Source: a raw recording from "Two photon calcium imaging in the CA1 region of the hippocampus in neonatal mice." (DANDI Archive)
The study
The authors image CA1 in awake, head-fixed mouse pups aged 5 to 12 days while recording spontaneous movements in most sessions. The collection was made to ask how the activity of pyramidal cells and inhibitory interneurons relates to the pup's own movements, and whether this changes with age.

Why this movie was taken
It is one session of many, an excerpt not chosen for its content, so it may be uneventful. Postnatal day 7 GAD-Cre pup 200103_200110_0, spontaneous activity, no stimulus, pyramidal cell layer. One grey panel shows GCaMP6s, virally expressed in pyramidal cells and interneurons; brightening reports calcium rises. The tdTomato channel marking interneurons is not shown, so the two types cannot be told apart by label. Recorded events: left forelimb twitches at 7.8, 48.2, 49.5 s; right forelimb at 8.9, 43.8-45.0, 48.1, 50.5, 51.5 s; left hindlimb at 32.7-34.2, 43.9-45.1 s; tail at 7.9, 20.5 s. The clip runs 0-59.36 s in 168 frames, about 0.36 s apart, each averaging 3 raw frames. Pixels are nominally 1 µm after 2x enlargement. Motion-corrected by the authors, edges trimmed, lightly smoothed, fixed contrast; movements can still shift the focal plane.

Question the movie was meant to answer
Which cells change in brightness, when, and does this bear any relation in time to the recorded twitches?

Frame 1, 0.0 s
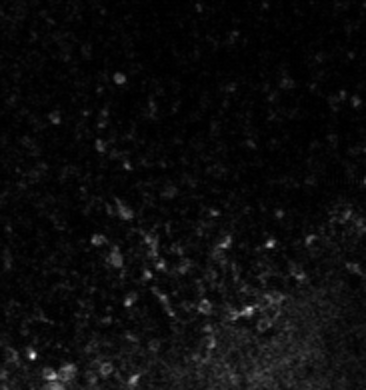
The CA1 network here is a week old: glutamatergic pyramidal cells packed into a layer, with scattered GABAergic interneurons whose axons are still building perisomatic inhibition. Spikes open voltage-gated calcium channels, and GCaMP6s turns the calcium entry into brightness that rises over a few hundred milliseconds and decays over a second or more, so closely spaced twitches may blur together. In other work on neonatal rodents, twitches send sensory feedback through the spinal cord, thalamus and cortex to the hippocampus, where bursts of activity often follow movement; in the second postnatal week this response shifts toward inhibition. The experiment asks whether these cells fire around the pup's own twitches.

No twitch is recorded until 7.8 s, so this frame samples the network before the first listed movement. Most of the layer is dim, as expected if few cells are firing. Several somata appear as rings because the indicator fills the cytoplasm and is largely excluded from the nucleus. A few compact bodies and short process-like segments are brighter, but one frame cannot separate recent firing from strong expression. The diffuse haze beside the ringed cells is probably neuropil, with unresolved dendrites and axons. Without tdTomato, no bright cell can be called an interneuron.

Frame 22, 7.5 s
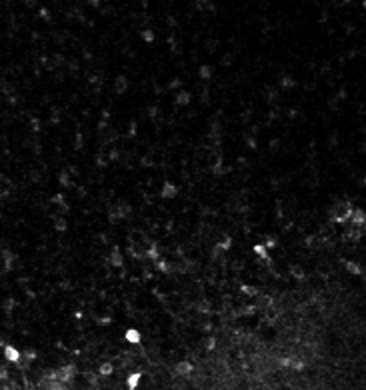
Before any listed twitch, CA1 neurons fire sparsely and largely out of step. A round cell bright at the start has dimmed to a faint ring, so its earlier brightness was a calcium transient rather than strong expression alone. Another soma lights at 1.4 s and fades over the next two seconds, different cells follow, and the layer is quietest around 5 s.

By 7.5 s, more cells are active together. Three somata in the lower left have become intensely bright since 6.4 s, one with a thin neurite visible, and many weaker cells have brightened too. Their neighbours stay in place with their shapes intact, so a focal shift is an unlikely cause. Such large rises probably reflect bursts of spikes.

This cluster comes just before the forelimb twitch at 7.8 s, so it is hard to explain as feedback from that twitch. It could be spontaneous, or related to a movement command or an unlisted movement; a small timing offset could also reverse the order.

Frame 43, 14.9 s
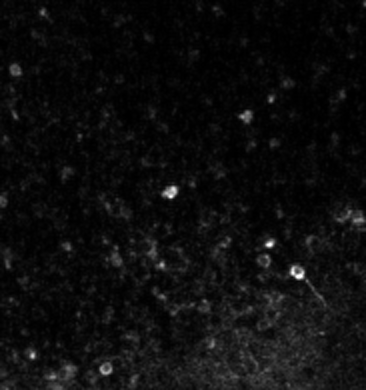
The network produces a broad, synchronized burst around the twitches, then returns to sparse firing. By 8.5 s, after the left forelimb and tail twitches at 7.8-7.9 s, about 80 of 366 sites that light at some point in the clip are bright, against 38 at 7.5 s, while the three early cells stay bright. Many remain lit at 10.0 s, and a cell at the left edge has become intense at 9.6 s, after the right forelimb twitch at 8.9 s. Most fade by 11.4 s, the slow decay expected of GCaMP6s. A focal shift could add to the 8.5 s rise, but hardly explains this decay across the field.

The timing fits sensory feedback recruiting CA1, probably relayed by entorhinal input, which drives early hippocampal bursts in rat pups [PMC11082381], and by CA3; CA1 itself has little recurrent excitation [PMC13742412]. However, the burst began before the first listed twitch, and the twitches are too close to separate their effects.

With no twitch listed after 8.9 s, single cells then fire: a central soma from 13.2 s and, at 14.9 s, a ringed soma whose process also lights, probably from spikes invading a dendrite or axon. Twitches are therefore not required for individual firing.

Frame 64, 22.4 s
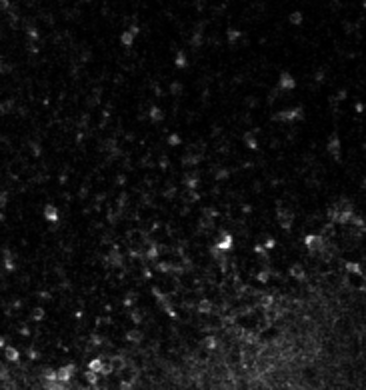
CA1 stays mostly in its sparse mode, with neurons firing one after another, but a branched neuron in the cell-sparse neuropil now fires strongly around the tail twitch. The soma with the lit process stays bright to 17.4 s, then fades to a faint ring by 19.9 s. A lower-right soma becomes intense at 17.4 s while two neighbours brighten weakly, and it has largely decayed by 21.3 s. Such transients probably reflect spike bursts, slowed by GCaMP6s decay.

Two well-separated cells, one on the right and one at lower left, are intense from 19.5 s, so the tail twitch at 20.5 s did not trigger them. The branched structure, faint at 19.9 s, is fully lit at 20.3 s: two trunks and long radiating processes brighten together, then fade over about 2 s, as expected when spikes invade a dendritic tree. Its rise begins before the listed twitch, or at most alongside it. Across the field, lit sites go only from about 40 to 48 and back to 36 by 21.3 s, so this isolated twitch recruited the layer weakly at most.

From 22.0 s more somata light, reaching 59 sites at 22.4 s. That is late for direct feedback and looks like a new rise, although some rings change shape and a focal shift may contribute.

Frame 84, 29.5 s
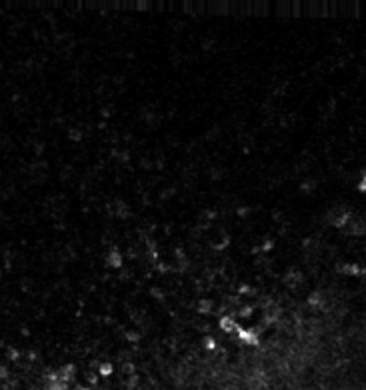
With no twitch listed since 20.5 s, CA1 fires in two broad waves, so movement is not needed even for population-wide activity. About 85 of 366 sites are lit at 23.1 s and 89 at 26.7 s, with a dip to 35 at 25.2 s; each wave matches the burst at 8.5 s in size, though it is weighted toward the lower half. The waves peak about 2.6 and 6 s after the tail twitch, whereas somatosensory stimuli evoke hippocampal bursts in rat pups within about 0.2 s [PMC10217913]. Spontaneous entorhinal or CA3 drive is therefore more likely. About half the cells lit in the second wave also took part in the first, more than expected by chance, so the two may share excitable cells or input. Cells stay in place, but a small depth change may sharpen some rings.

Firing patterns differ between cells. A spindle-shaped cell with processes lit at both ends fades by 27.0 s, while a lower-left soma stays bright from 23.1 to about 29 s, outlasting a single GCaMP6s decay and suggesting repeated bursts. As the second wave decays, two adjacent somata light together by 28.4 s, perhaps through shared input or coupling.

At 29.5 s the top edge lacks image data, so the tissue has probably shifted, perhaps with an unlisted movement. Fading had begun earlier, but the dim upper layer cannot be read entirely as silence.

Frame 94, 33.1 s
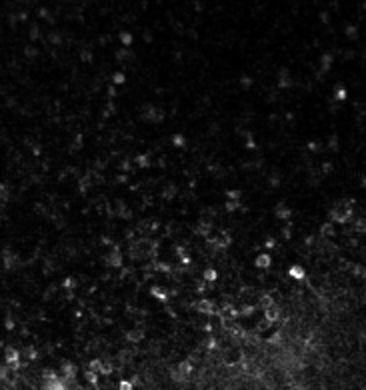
CA1 moves from sparse firing into another broad activation, this time overlapping the left hindlimb movement starting at 32.7 s. From 29.5 to 31.3 s, activity passes between individual cells: the adjacent pair fades, while at lower left the long-active soma dims and its neighbour lights, peaking with a short neurite at 31.3 s.

Lit sites rise from 22 at 32.3 s to 34 at 32.7 s and 52 at 33.1 s, including several in the previously dim upper layer. One lower-right soma becomes intense with its thin process between 32.3 and 33.1 s, while nearby ringed cells keep their shapes, so this is probably a real spike burst rather than a focal shift.

The timing fits sensory feedback within about 0.4 s of movement onset. However, two ringed somata and a neurite were already lit at 32.0-32.3 s, so some recruitment may have preceded the movement, and similar waves arose near 23 and 26.5 s without a listed movement, so coincidence is possible. Tissue was also returning from its earlier displacement until about 32.0 s, and a depth change could still add to the broad rise.

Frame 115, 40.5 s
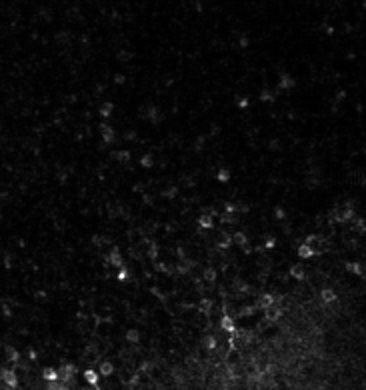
CA1 finishes its movement-linked burst in sequence rather than in unison, then falls quiet and begins firing again without a listed twitch. About 80 sites are lit from 33.4 to 34.1 s; as the hindlimb movement ends, the brightest are different cells from those at 33.1 s. At 34.5 s a soma at the edge of the cell-sparse neuropil fires strongly with its stout process, and it stays intense past 35.5 s while most others dim. This staggered recruitment fits sensory input prolonged by entorhinal or CA3 drive.

The branched structure that lit at 20.3 s brightens weakly at 35.5 s and more strongly at 37.0-37.7 s, while the layer is fading. With no twitch listed since 34.2 s, its larger rise is too late for direct feedback. When the soma and its process relight at 40.5 s the branches are dim, so they probably belong to another neuron.

The layer is quiet from about 38.0 to 39.8 s, with 10 to 14 sites lit, as GCaMP6s signals decay; inhibition or spike-triggered potassium currents may also suppress firing. By 40.5 s scattered somata, including two at lower left, are bright again. This renewed firing is probably spontaneous.

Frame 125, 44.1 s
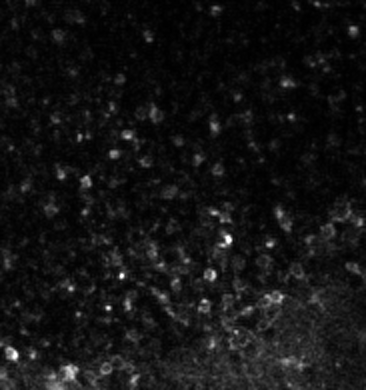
CA1 recruits cells progressively before the next movement, so much of the activity visible at 44.1 s cannot be feedback from it: lit sites climb from 19 at 40.5 s to about 80 by 43.4 s. The soma at the neuropil edge fades with its process after 41.6 s, and an elongated neurite nearby lights at 41.2-41.6 s, then dims. Other neurons take over in turn. One in the mid-layer rises from 41.6 s, peaks by 42.3 s and decays over nearly two seconds, as expected of GCaMP6s after a spike burst. A ringed soma and a cell at the lower-left edge are strong by 43.0 s, already fading at 44.1 s.

Right forelimb and left hindlimb movements begin at 43.8-43.9 s. By 44.1 s, with 94 sites lit, a central soma is intense and more upper-layer cells are bright, but the central soma began brightening at 43.4 s. Movement-evoked input may be adding to spontaneous network drive, probably entorhinal or from CA3, though GCaMP6s has barely had time to report it. Some rings and processes changed together around 42.3 s, so a depth shift may contribute.

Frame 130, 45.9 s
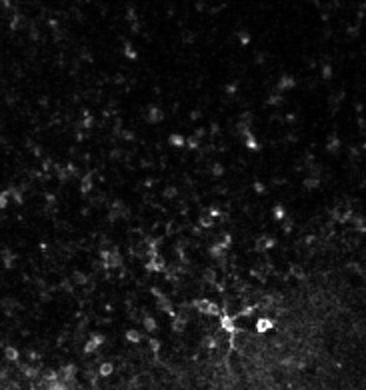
CA1 is now broadly active, and during this longer limb movement it passes strong firing from cell to cell on top of that. Lit sites peak near 99 at 44.4 s, more than in the burst at 8.5 s, fall to about 70 by 45.5 s, then start rising again after the movement. Since 82 were lit just before it began, the movement adds only part of this. Within it, the central soma fades, a mid-layer cell lights by 44.4 s and stays bright, and a triangular soma and the process above it peak around 44.8-45.1 s before decaying. A ringed soma at the neuropil edge jumps to intense between 44.8 and 45.1 s, as the movement ends, and remains so.

About 0.8 s after movement ends, the neuron beside it that fired at 34.5 s does so again: its soma and processes, one stout and forking into the neuropil, light together at 45.9 s. They were already faintly visible at 45.5 s, so a focal shift alone is unlikely; a spike burst probably invades its dendrites. It looks multipolar partly because neighbouring cells touch it, and the stout process could be an apical dendrite, so its shape does not settle whether it is a pyramidal cell or an interneuron.

The delay fits entorhinal or CA3 drive outlasting sensory feedback, though spontaneous firing remains possible.

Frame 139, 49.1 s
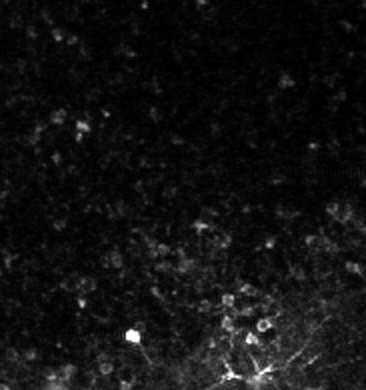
CA1 makes a second peak after the movement (85 sites at 46.2 s), lets it decay to 24 by 48.0 s, then responds to near-simultaneous twitches of both forelimbs (48.1-48.2 s) with local rather than field-wide firing, 47 sites by 49.1 s. At 46.2 s a spindle-shaped body touching the neuron with the stout process becomes intense, probably a second neuron. Both fade through 48.3 s as GCaMP6s signals decay, and the upper layer becomes sparse.

The branched structure in the cell-sparse neuropil, barely visible at 48.0 s, emerges at 48.3 s and peaks at 48.7 s, remaining bright at 49.1 s. The nearby ringed soma relights, its neighbours brighten, and a lower-left soma already active from 46.9 s surges with its process. The neuron with the stout process keeps fading, which argues for selective recruitment, though a depth shift may contribute.

The timing fits sensory feedback, with most brightening after the twitches, but the same branches lit near 37 s with no twitch. Their two trunks rise and fall together, as they did at 20.3 and 37 s, so they are probably one neuron, or two tightly coupled, with the soma out of view. Such a cell could be an interneuron in a dendritic layer, but shape and position cannot prove it.

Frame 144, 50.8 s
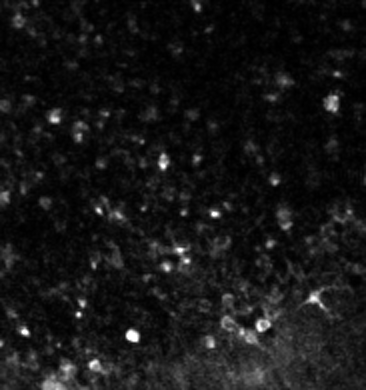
CA1 shifts from the local response at the neuropil edge to recruitment spread across the layer, during closely spaced forelimb twitches (left at 49.5 s, right at 50.5 s). Lit sites climb almost steadily, from 47 at 49.1 s to 85 by 50.8 s, and the upper half joins, so no single twitch marks a clear step. The branched structures fade through 50.8 s, as expected of GCaMP6s decay, while the lower-left soma stays intense. A mid-right soma lights by 49.4 s, too early to be called feedback from the left twitch, but an upper-right soma surges by 49.8 s and others follow, which fits sensory input relayed through entorhinal cortex or CA3.

Between 50.1 and 50.5 s a multipolar neuron bordering the neuropil lights abruptly with its processes, along with several central somata. Nearby ringed cells keep their shapes, so a spike burst is likely. It was already rising at 50.1 s, before the right twitch, so delayed effects of earlier twitches or spontaneous firing fit better. Its shape suggests an interneuron but cannot prove it.

By 50.8 s more upper-layer somata are lit, but some ringed cells have changed shape, so a depth shift may contribute.

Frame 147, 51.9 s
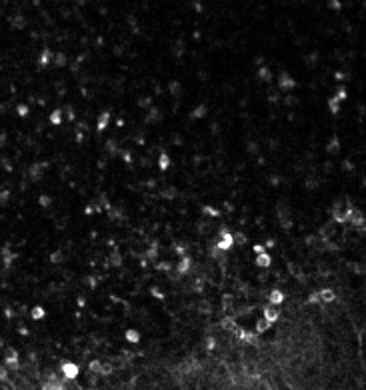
CA1 reaches its broadest activation so far, about 117 of 366 sites at 51.5-51.9 s against about 80 at 8.5 s, at the top of a climb that began at 48 s and runs through four twitch times. About 0.7 s after the right forelimb twitch at 50.5 s, new neurons join, so much of this activity precedes the next right twitch at 51.5 s. By 51.2 s two ringed somata have brightened beside the one already lit at the neuropil edge, a ringed soma farther into the layer has appeared, and a lower-left soma has become intense. A central soma keeps brightening from 51.2 to 51.5 s while its neighbours hold their shapes, so it is probably firing a spike burst. Upper-left somata join at 51.5-51.9 s, too close to the second twitch to assign to it. Repeated sensory feedback relayed by entorhinal cortex or CA3 could build up in this way, though a spontaneous wave remains possible.

The multipolar neuron fades through 51.9 s with a time constant of about 0.9 s, close to other cells here, so GCaMP6s decay after its burst can explain it. A ringed soma beside it lights separately.

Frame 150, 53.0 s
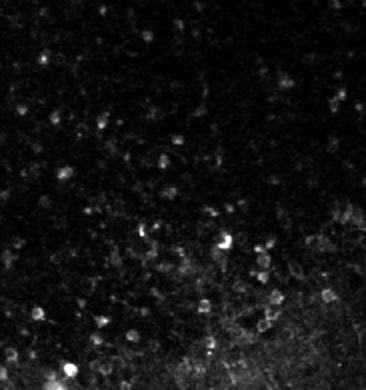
CA1 passes its peak and begins to wind down after the right forelimb twitch at 51.5 s, the last movement listed, while a few new cells still join. Lit sites fall from about 117 at 51.9 s to 79 at 53.0 s as cells dropping out overtake newcomers. By 52.3 s two small bodies left of the central soma have lit, as has a soma just below the ringed cell on the right; an upper-left soma and a ringed soma in the lower layer emerge and strengthen by 52.6 s. Meanwhile, the three ringed cells at the neuropil edge and the upper-left somata active at 51.9 s fade gradually, as expected of GCaMP6s decay. New cells rising while established ones decay in place points to continued firing in a shrinking set more than a focal shift, although some rings blur by 53.0 s.

The late joiners could reflect sensory feedback relayed by entorhinal cortex or CA3, but earlier twitches and the wave already under way may be enough, since no fresh population rise follows this twitch. The central and lower-left somata stay intense throughout, probably through repeated spiking, although their strong signals saturate the display and hide their early decay.

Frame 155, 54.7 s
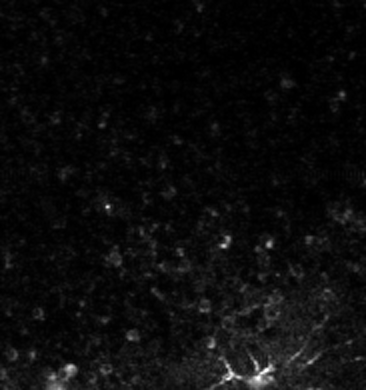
CA1 pyramidal-layer activity runs down while the branched neuron or neurons in the cell-sparse neuropil fire on their own schedule. From 53.0 to 54.7 s lit sites drop from 79 to 14, and most somata fade smoothly in place, including the central and lower-left cells that had stayed intense, so their strong firing has probably stopped and GCaMP6s is decaying.

Between 53.3 and 53.7 s the branched structure relights abruptly, with long processes radiating into the neuropil, brighter than in its earlier firing at 20.3, 37.3 and 48.7 s. It stays bright to 54.4 s and dims by 54.7 s. Nearby ringed cells keep their positions and shapes, so a spike burst invading the dendrites is more likely than a focal shift. Both trunks rise together, as they have each time, so they are probably one neuron or two sharing input.

This burst comes about 2 s after the last listed twitch, too late for direct feedback. Together with the lighting near 37 s, it argues that this neuron does not simply follow movement. It often fires when the layer is fading or quiet. If it is GABAergic, it could help keep the layer quiet, but the layer's fading began before it lit.

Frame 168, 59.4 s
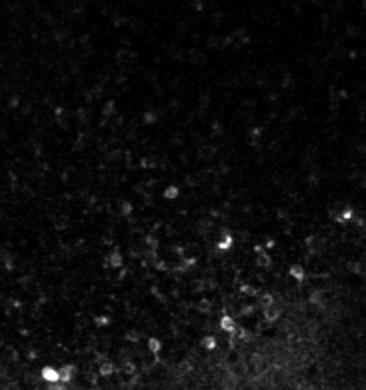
CA1 falls quiet about 4 s after the last listed twitch, then rebuilds firing cell by cell with no further movement recorded. The layer is dimmest near 55.5 s, with about 5 sites lit, a lull like those after earlier waves, as the branched neuropil structures fade away by 57.9 s at a rate fitting GCaMP6s decay. A lower-left soma turns intense at 56.2 s, two mid-layer somata brighten by 56.9 s, and the lower-left cell's neighbour joins by 58.6 s.

By 57.9 s the ringed soma that fired at 14.9 and 33.1 s fires strongly again and lights its thin process running into the neuropil, probably a dendrite. The process dims before the soma, as expected if its small volume clears calcium faster. By 59.4 s the central soma has relit, with others near the neuropil edge, while older rings hold their shapes.

This renewal is probably spontaneous, perhaps helped by waning inhibition. Across the clip, the number of lit sites rises after listed movements by more than in about 96% or more of time-shifted comparisons, but this rests on five bouts, focal shifts could add to it, and bursts also start before or without movement, so the link is loose.

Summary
Week-old CA1 alternates between sparse, one-by-one firing and broad waves lasting a few seconds. Spikes admit calcium, which GCaMP6s reports with a decay time constant near 1 s here. Of 366 sites that light during the clip, 17 are bright at 0.0 s. Recruitment builds from 5.7 s, with three lower-left cells firing strongly by 7.5 s and about 80 sites lit by 8.5 s around forelimb and tail twitches, fading by 11.4 s. Sparse firing follows, then two waves of 85-89 sites near 23 and 26.5 s with no twitch close by. Another of about 80 sites overlaps the hindlimb movement (33.4-34.1 s), then declines to a lull at 38-40 s. Cells re-engage from 40.5 s, before limb movements at 43.8 s, reaching about 99 sites at 44.4 s and 85 at 46.2 s. The forelimb twitches at 48.1-51.5 s accompany first local, then layer-wide recruitment, the largest of the clip (117 sites at 51.5-51.9 s). The layer quiets to 55.5 s, and scattered somata fire again by 59.4 s. Sensory feedback relayed by entorhinal cortex or CA3 could explain part of the movement-linked activity, but spontaneous network drive clearly contributes.

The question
The movie answers partly. Individual cells clearly brighten and decay at different times, and lit sites rise after listed movements more than in about 96% or more of time-shifted comparisons, from only five bouts. The link is loose. Activity was building before the movements at 7.8 and 43.8 s, the isolated tail twitch at 20.5 s had little clear effect on the layer, and the waves near 23 and 26.5 s, as large as the one at 8.5 s, had no close listed twitch. In two other P7 pups, broad rises also often began 1-4 s before a twitch. Twitches are therefore not required even for broad firing, and feedback cannot be proved. Clustered twitches, slow GCaMP6s decay, 0.36 s sampling and focal shifts (notably 29.5 s) blur the order. Without tdTomato, pyramidal cells and interneurons cannot be compared.

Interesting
1. One branched structure in the cell-sparse neuropil fires at 20.3, 37.3, 48.7 and 53.7-54.4 s, and weakly at 35.5 s. Only two of these fall near a listed twitch, and several come while the layer is fading or quiet. Its two trunks rise and fall together, so it is probably one neuron or two sharing input, perhaps a dendritic-layer interneuron with separate drive. I am confident of the events, but not of cell type. The tdTomato channel and repeated imaging at a fixed depth would test this.

2. Lulls follow several waves (11.4-14.2, 38-40 and 55.5 s, and 29.5-31 s, where displacement interferes), which could reflect inhibition, spike-triggered potassium currents or simply missing input. Confidence is low, because activity after the 46.2 s peak fell less far before the next rise. Silencing interneurons, or testing the network's response to a sensory stimulus during lulls, could separate these.

3. Somata farther from the neuropil are dim at 0.0 and 59.4 s but many light at 44.1 and 51.9 s, whereas cells near its edge stay intermittently active. Sublayers may differ in birth date, input or inhibition. Confidence is low to moderate, because a tilted or shifting focal plane could mimic this. Volumetric imaging with birth-dated cells and per-cell twitch-triggered averages, compared against shuffled twitch times, would test it.

